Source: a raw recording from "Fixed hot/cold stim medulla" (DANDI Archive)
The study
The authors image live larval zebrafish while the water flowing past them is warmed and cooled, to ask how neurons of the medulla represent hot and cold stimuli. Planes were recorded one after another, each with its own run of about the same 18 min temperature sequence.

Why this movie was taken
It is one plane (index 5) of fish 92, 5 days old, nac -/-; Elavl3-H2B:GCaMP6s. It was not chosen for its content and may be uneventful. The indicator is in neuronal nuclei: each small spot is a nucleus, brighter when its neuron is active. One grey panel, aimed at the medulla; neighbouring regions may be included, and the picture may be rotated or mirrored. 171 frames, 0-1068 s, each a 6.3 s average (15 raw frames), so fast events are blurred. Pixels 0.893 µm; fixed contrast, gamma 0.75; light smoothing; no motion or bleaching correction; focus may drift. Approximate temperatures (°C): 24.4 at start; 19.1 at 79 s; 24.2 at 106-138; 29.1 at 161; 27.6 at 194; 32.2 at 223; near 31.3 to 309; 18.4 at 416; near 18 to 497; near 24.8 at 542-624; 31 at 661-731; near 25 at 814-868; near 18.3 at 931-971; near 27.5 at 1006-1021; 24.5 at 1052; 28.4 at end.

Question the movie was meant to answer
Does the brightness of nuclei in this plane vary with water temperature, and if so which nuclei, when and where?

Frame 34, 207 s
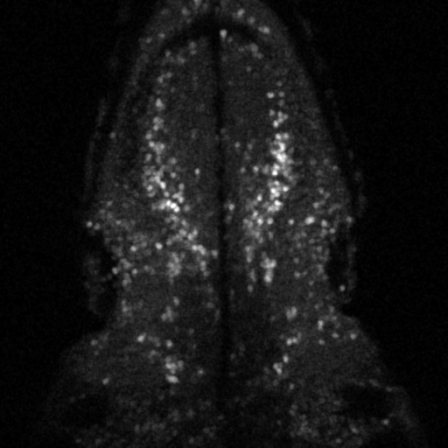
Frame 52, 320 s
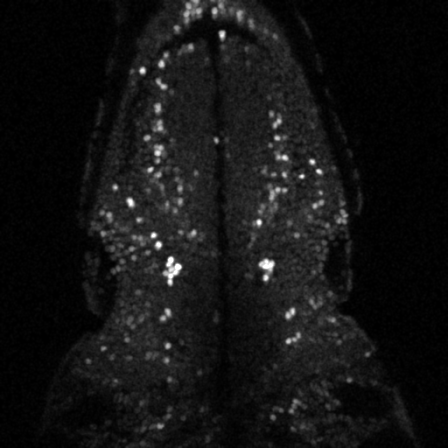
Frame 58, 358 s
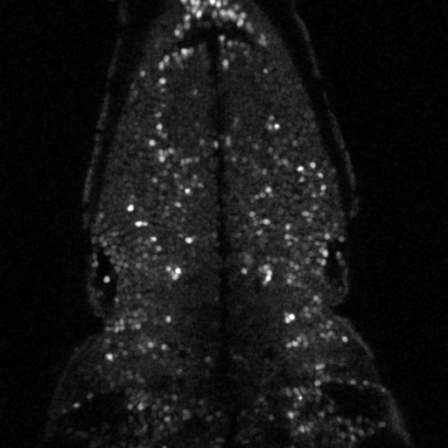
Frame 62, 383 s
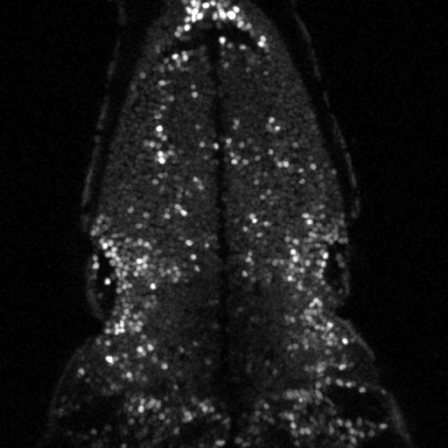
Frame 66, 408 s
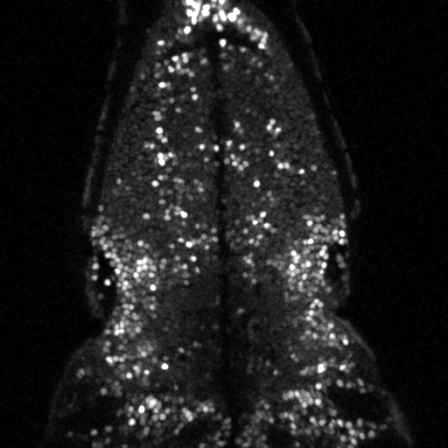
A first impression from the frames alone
Paired clusters behave differently on the way into heat and on the way out. Seen: the clusters are compact and brightest at 320-333 s and 760-766 s, with nearly the same form each time. On the way into heat, at 182 s, and in the final warming at 1068 s, only faint or no signal lies there, although the columns are partly present. In the second plateau they emerge by 697 s and strengthen before the plane changes. Inference: if the same depth is crossed in both directions, this asymmetry favours activity that accumulates in heat or rises on relief, not movement alone. It could be a discrete bilateral nucleus. The matching of planes between warming and cooling is only approximate.

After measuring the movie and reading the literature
Paired hindbrain clusters stay bright after heat
In one plane of one young zebrafish, two mirror-image groups of hindbrain nuclei were dark or dim while the water warmed, brightened over about a minute of sustained heat, and stayed bright as it cooled back through the same temperatures.

Two compact, mirror-image groups of nuclei in one hindbrain plane of one larva behave differently on the way into heat and out of it. Both clusters do so in both heat plateaus. They are dark in the second and final warmings but already faint in the first, strengthen in sustained heat, and are brightest in early cooling. The first reader's description holds.

The focal plane moves with temperature, so depth was matched by tissue texture with active nuclei suppressed and the clusters excluded. For frames alike in texture and within 1.5 °C, warming brightness is below half of cooling in 32 of 35, 37 of 40 and 47 of 58 pairs for the three warmings. These pairs share frames. The exceptions are pairs in which both frames are dark, plus three in the first warming that are dimmer but not by half. Warming frames also lie within the depth range crossed on cooling in which the clusters are bright. Against this, matches close to the clusters are loose, and the jump at 741-748 s coincides with a focus change, so part of the cooling peak is optical.

Build-up in heat is better supported than relief. At a constant 31.0 °C the clusters rise from about 6 to 74; brightness follows time after depth is removed (partial r 0.97; 0.73 in the first plateau). A leaky temperature model gives about 45 s of memory, whereas heat nuclei selected for early onset need none. That model ignores depth. A relief component is not excluded.

The repeat is partial. Another fish (72) has a smaller, roughly mirror-placed pair that is dimmer on first warming in 16 of 16 matched pairs, but its plateau rise cannot be separated from depth, and its other warmings gave no informative pairs. Scattered slow heat regions occur in every movie analysed, and 35 of 68 late-bright regions in this plane are dark on warming. The clusters may thus be a dense part of a wider slow-heat class.

The data are single-plane 6.3 s averages, without projection. Averaging blurs onsets by seconds but cannot create a delay of tens of seconds; clipping at peak only understates brightness. Missing motion correction is the real hazard and is reduced, not removed.

Seen: hysteresis and slow build-up of fluorescence in these two clusters. Untested: cause, spiking, identity, and whether temperature or a heat-evoked state drives it. The nearest paper opened describes medulla noradrenergic neurons and states lasting tens of seconds, driven by futile swimming. Left as new is a heat-driven mirror-image pair; slow hindbrain heat responses are, from memory, a known kind.

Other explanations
1. Focal movement alone, about 10%. For: plane jumps at about 201-207, 653-660 and 741-748 s; loose local matches. Against: bracketing in depth, matched-pair counts, and plateau rise independent of the depth coordinate.

2. Relief response. For: peaks fall in early cooling. Against: most of the rise occurs at constant heat, and the cooling step coincides with a focus change. Alone about 4%; as an added component about 25%, not excluded.

3. Tissue or water temperature lag, about 5%. For: tissue temperature not measured. Against: fast heat nuclei in the same plane follow within a frame or two, though these were selected for early onset.

4. Slow nuclear calcium indicator, about 3%. Against: the same indicator in fast nuclei shows no 45 s lag.

5. Indirect heat-evoked state (struggling, arousal, autonomic drive) rather than temperature itself. This is a cause within the best explanation, about as likely as direct integration; no behaviour is supplied.

6. Not a discrete special nucleus but the densest part of a widespread slow-heat class. Supported by slow regions in every analysed movie and by 35 of 68 late-bright regions in this plane being dark on warming. Quite likely, about 50%, and compatible with the best explanation.

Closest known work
Nearest opened: PMC12265949 (opened). Same: larval zebrafish medulla, a neuron population (NE-MO) whose activity drives a state lasting tens of seconds, through astroglia and lateral medulla neurons. Differs: driven by futile swimming; the passages read do not concern heat. No identity with the present clusters was tested. Left as new: heat as the driver, a mirror-image pair, warming/cooling hysteresis.

PMC13121368 (opened): whole-brain mapping; passages seen concern acoustic stimuli, not temperature.
PMC12393609 (opened): mentions heat only incidentally.
PMC12262466 (not opened, abstract): hindbrain flow coding.

From memory only, a lead: larval zebrafish hindbrain heat neurons with fast and slow dynamics (Haesemeyer and colleagues, 2018). PMC5985529, tried from memory, is not in the open collection.

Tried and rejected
- Texture correlation without suppressing active nuclei: replaced, because activity could inflate matches.
- Registering to planes 2 and 12 for a micron depth scale: correlations 0.3 or less with implausible shifts.
- Splitting clusters into single nuclei: 2 peaks a side resolved, so no cell count.
- 'Fast' mask in fish 72: R2 0.36, not used.
- Reading the 741-748 s jump as relief: coincides with a focus change.
- Using fish 72's plateau rise as independent proof of slow accumulation: withdrawn, confounded with depth.
- Claiming slow late-heat nuclei are confined to the clusters: withdrawn.

